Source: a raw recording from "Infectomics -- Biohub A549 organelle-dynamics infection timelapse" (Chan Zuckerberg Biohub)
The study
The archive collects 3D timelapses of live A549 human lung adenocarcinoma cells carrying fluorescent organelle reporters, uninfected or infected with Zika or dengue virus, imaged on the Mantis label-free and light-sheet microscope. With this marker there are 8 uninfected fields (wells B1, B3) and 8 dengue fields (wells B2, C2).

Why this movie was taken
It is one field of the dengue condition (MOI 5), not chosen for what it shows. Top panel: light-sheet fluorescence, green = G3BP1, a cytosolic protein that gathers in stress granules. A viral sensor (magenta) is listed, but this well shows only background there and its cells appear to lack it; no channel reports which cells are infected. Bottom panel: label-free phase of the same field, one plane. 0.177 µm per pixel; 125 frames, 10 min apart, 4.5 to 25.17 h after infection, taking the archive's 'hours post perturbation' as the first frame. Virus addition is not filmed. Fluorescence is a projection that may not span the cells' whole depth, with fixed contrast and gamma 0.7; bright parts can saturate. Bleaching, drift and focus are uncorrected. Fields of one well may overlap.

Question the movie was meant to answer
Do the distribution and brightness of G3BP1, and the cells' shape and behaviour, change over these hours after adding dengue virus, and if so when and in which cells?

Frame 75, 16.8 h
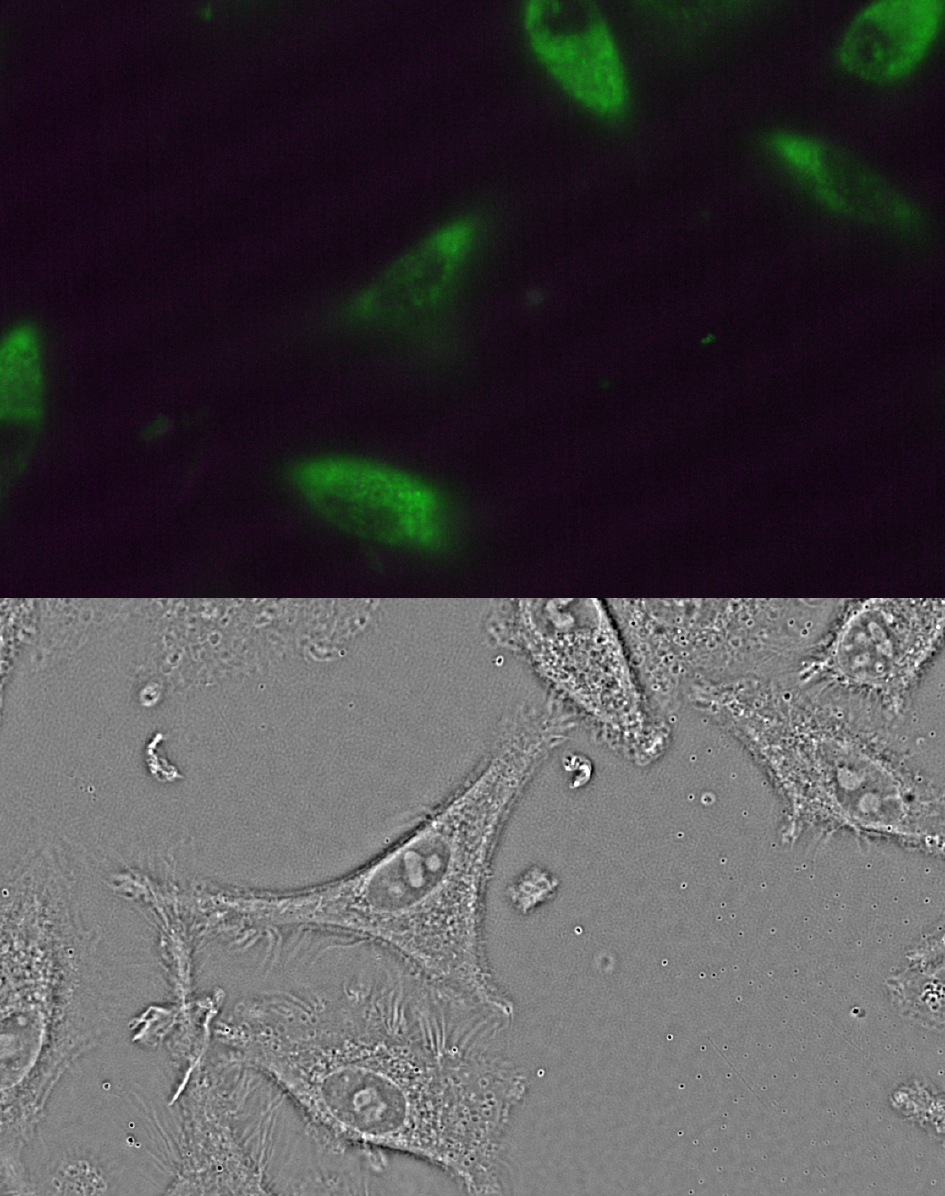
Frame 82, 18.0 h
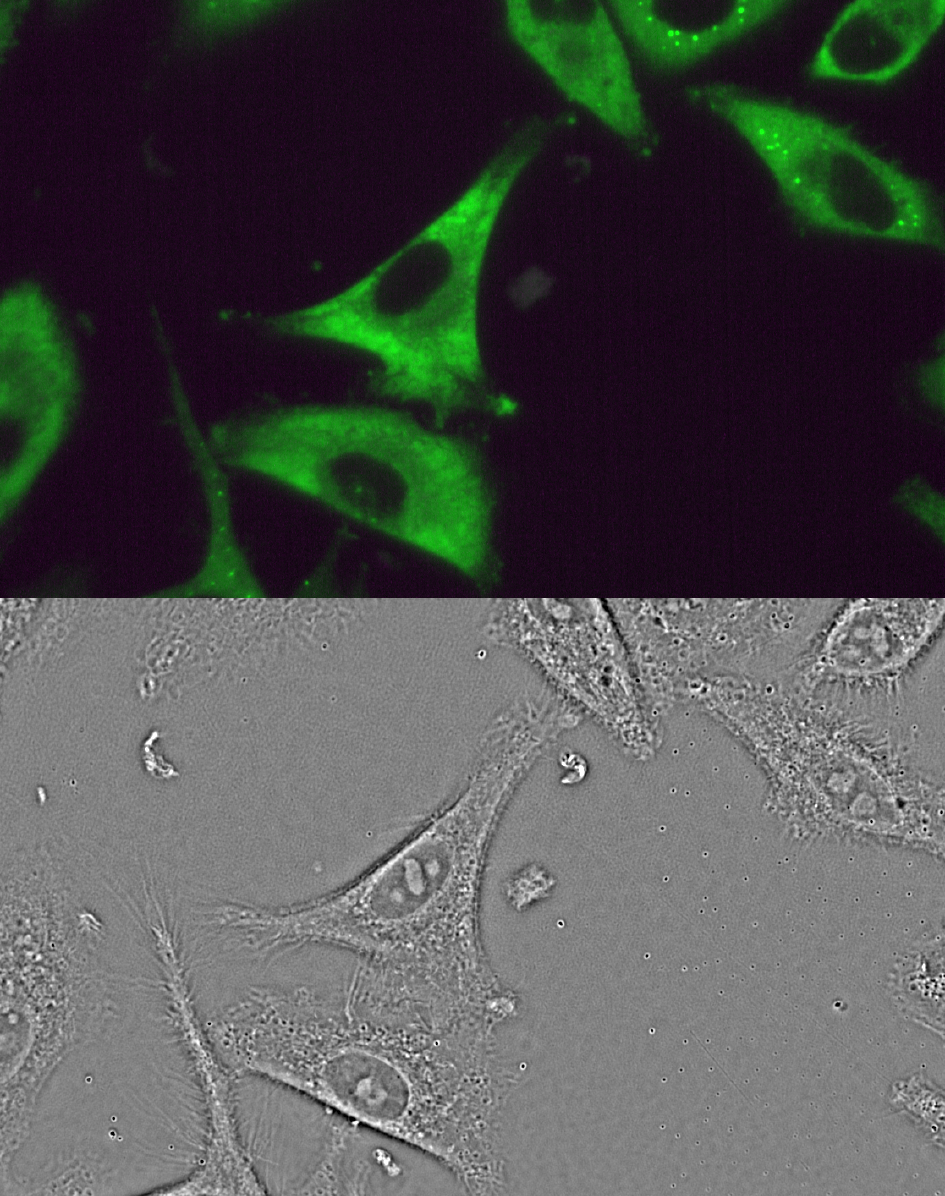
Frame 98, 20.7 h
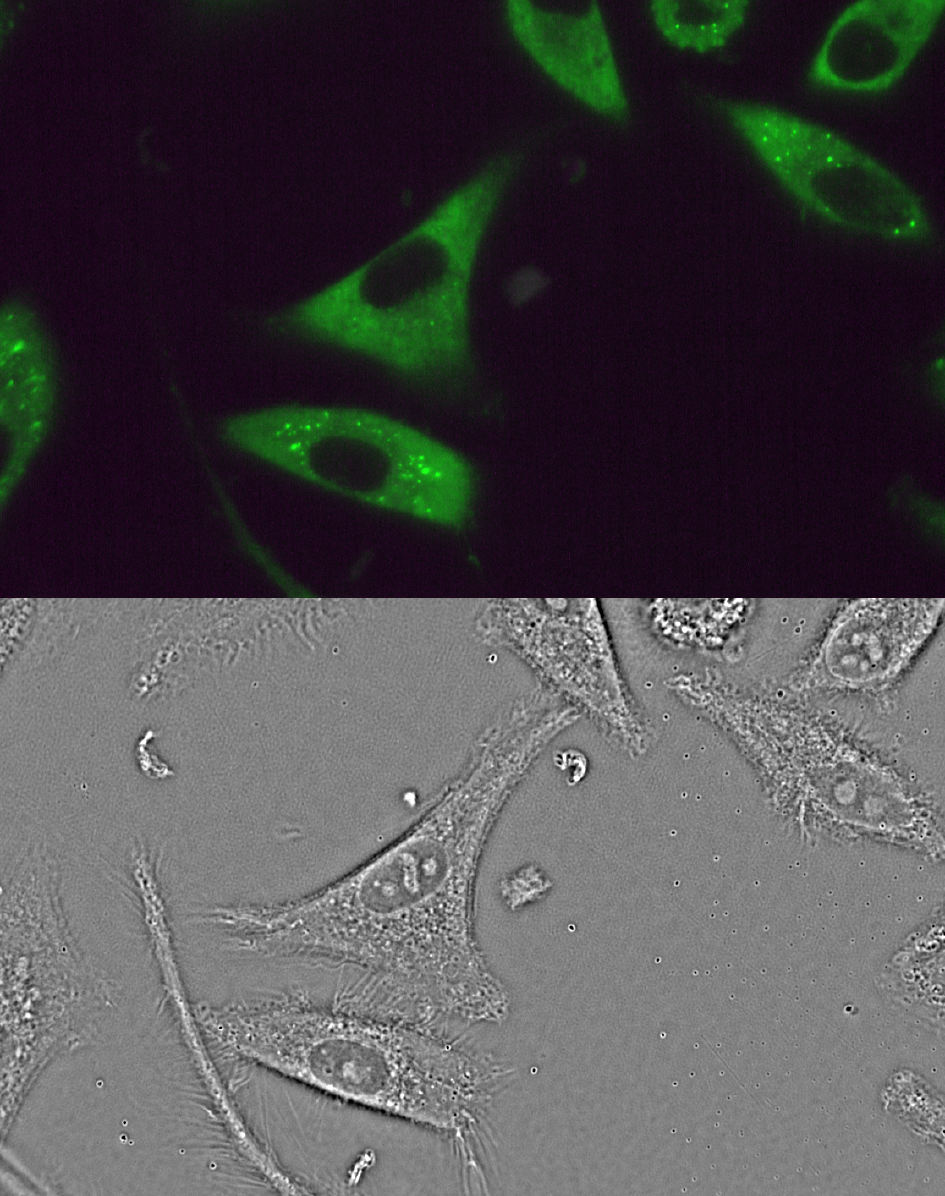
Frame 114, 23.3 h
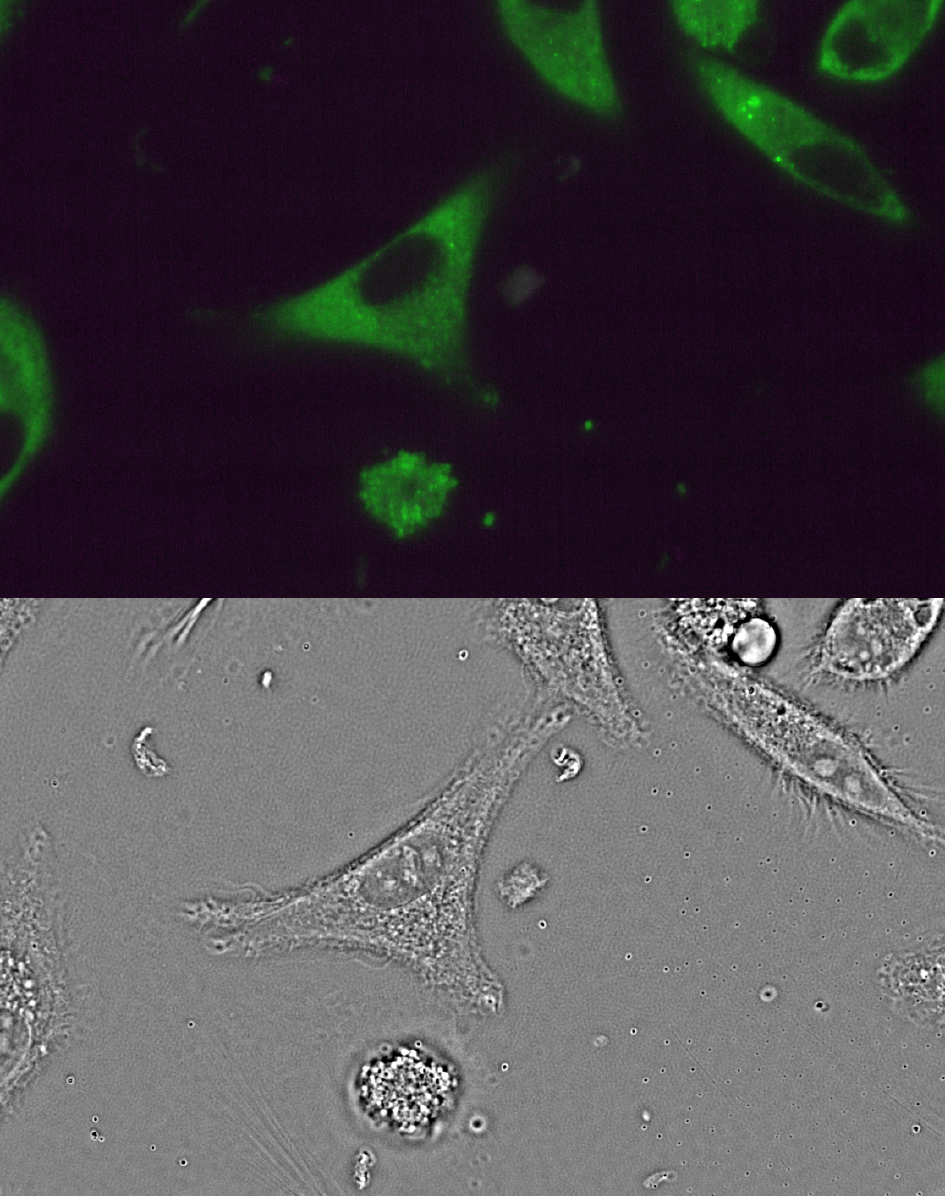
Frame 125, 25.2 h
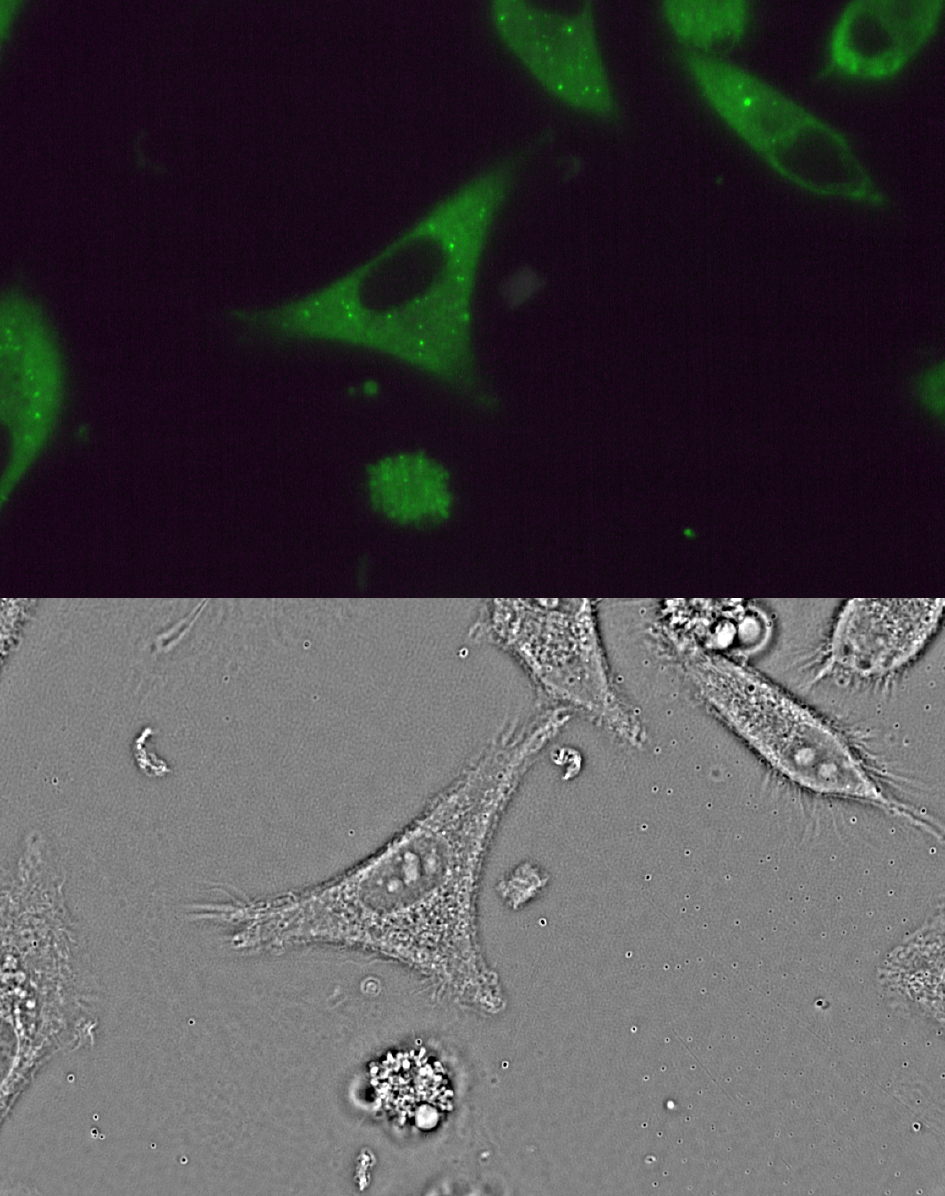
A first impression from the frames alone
Sister cells condense G3BP1 in alternating rounds rather than together. Seen: the lower sister has puncta at 15.8 h and is nearly smooth by 17.5 h. The upper sister switches on at 18.2 h and fades by 20.7 h. The lower switches on again from 20.0 h until it collapses, and the upper again from 23.7 h. Two onsets in one cell are about 4 h apart and in the other about 5.5 h. Opposite changes in the same frames argue against focus alone. Known: eIF2α phosphorylation countered by GADD34 can make stress granules come and go in hepatitis C-infected cells, whereas in dengue-infected Huh7 cells granules were mostly absent with only sporadic oscillation. Inference: each cell may run its own stress-recovery cycle, offset by viral load or kinase level. With only two rounds per cell, the alternation could be chance.

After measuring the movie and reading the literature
Sister cells' G3BP1 specks cycle out of step
In one dengue-exposed culture, two cells born from the same division each gathered the stress-granule protein G3BP1 into specks, dissolved them and gathered them again hours later on different schedules, but with only one pair and two rounds each this is no more than two unrelated neighbours would show by chance.

The tests that would settle this cannot be run here: no full-depth stacks, no infection, translation or kinase readout, no second granule marker, and only one sister pair. The one test of alternation that could be run came out against it.

A cell dividing at about 4.7 h after dengue was added leaves two daughters that stay neighbours. For eleven hours G3BP1 is smooth in both. The lower sister gains bright cytoplasmic specks within one 10-minute frame at 15.8 h (contrast 0.42 to 0.73), fades by about 17 h, stays smooth about three hours and starts again at 20.0 h until it blebs and collapses near 21.8 h. The upper is flat through the lower's first round, switches on at 18.2 h (0.34 to 0.63), fades by 20.7 h and starts again at about 23.7 h. The first reader's times are right, for 2 of 2 sisters.

'Alternating' is weaker. They shared 3 of 41 frames against 5.8 expected, and 29% of circular shifts overlap as little. Some unrelated neighbours never overlap at all. The sisters are out of step; nothing shows that they take turns.

Could the projection have made it? Not as a whole: the two cells change oppositely in the same frames. But depth is unsampled, my sharpness score is lower in the smooth periods, the phase index belongs to another plane, and the upper nucleus is hazy for part of its smooth interval. Frames 113-114, just before its second onset, look clear and smooth.

Two clear rounds appear in 4 of 6 tracked cells of this field, one of them by metric only, and in 2 of 6 usable tracks in two other fields of the same, possibly overlapping, well; three others there stay on. Intervals vary from about 4 to 10 h in clear cases, so there is no fixed period. In two uninfected fields 4 of 5 tracked cells stay smooth, but one forms specks late, with a brief dip and return. Dengue as the cause is therefore likely but untested, with one well measured per condition.

The likeliest reading is unsynchronised, reversible stress-granule-like condensation in single cells. The PKR/eIF2alpha-GADD34 loop and the offset by viral load are inference.

The record has no paper. The nearest paper opened reports asynchronous assembly and disassembly in G3BP1-GFP A549 cells with Sendai virus; another cites few sporadic oscillations in dengue-infected Huh7 and found none. Ruggieri 2012, probably closest, could not be opened. What is left is a new instance in dengue-exposed A549 cells and one lineage-resolved pair.

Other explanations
1. Real coupling or alternation of the sisters: about 5%. For: low overlap. Against: 29% of shifts overlap as little; rounds overlap at 94-96; unrelated pairs with zero overlap. Low power, so not excluded.
2. Focus or slab shift producing some of the losses: about 10% for the whole pattern, more for the upper sister's second OFF period. For: lower sharpness when smooth, hazy nucleus at about 97-111, projection may miss depth. Against: opposite same-frame changes, filopodia visible in the smooth lower sister at 82-84, clear smooth frames 113-114.
3. As the cause of the puncta, imaging light, culture stress or a well effect instead of dengue: not excluded. For: 1 of 5 uninfected tracked cells made puncta; one well per condition was measured. Against: the other 4 stayed smooth under the same imaging.
4. RNase L-dependent bodies or other G3BP1-positive granules: cannot be separated without markers; would change the name, not the timing.
5. Unequal infection or inheritance between sisters: compatible, untestable in this well.

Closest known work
Nearest opened: PMC10695362 (2023), passages opened: G3BP1-GFP A549 cells with Sendai virus, granules form and disassemble 'asynchronously', some cells die with them. Same cell line, marker and asynchrony; differs in virus, sampling (6 h or 30 min) and no sister comparison in the passages read. It also says asynchronous granules are seen in HCV infection.
PMC5225315 (2017), passages opened: cites 'few sporadically oscillating SGs' in dengue-infected Huh7 and itself detected none there; translation repression by dengue in A549. Differs: A549, live cells, sisters.
PMC3873964 (Ruggieri 2012, dynamic oscillation of translation and stress granules in virus infection): not available, known by its title and through PMC5225315; probably the closest, and I could not check whether it compares daughters or neighbours.
PMC13497286 (2026), passages opened: live G3BP1 every 10 min with MHV and SFV, population means.
PMC10653888 (abstract only): dengue/Zika eIF2alpha phosphorylation is PKR-dependent. PMC7008361 (abstract only): RNase L bodies.
Left as new: repeated rounds in dengue-exposed A549 cells and one lineage-resolved sister pair.

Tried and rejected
Low-contrast spot counts (0.12, 0.20) follow cytoplasmic texture; the 0.30 cut and the 99.8th percentile separate ON from OFF. The first detector run gave no output. Cell E hovers at threshold because of its bright rim, with no clear puncta by eye, so its ON runs and overlaps were discarded. Threshold was 0.45 in the main field and 0.5 elsewhere. In B_2_000001, pairA's track failed (cell dies, track jumps) and its presumed sister relation to pairB was not verified. C2 was judged by eye only. Single-frame spikes (cell A near 18.5 h) were median-filtered. Edge sharpness was rejected as a focus proof because puncta raise it. Two uninfected B1 fields and one C2 field were not opened.

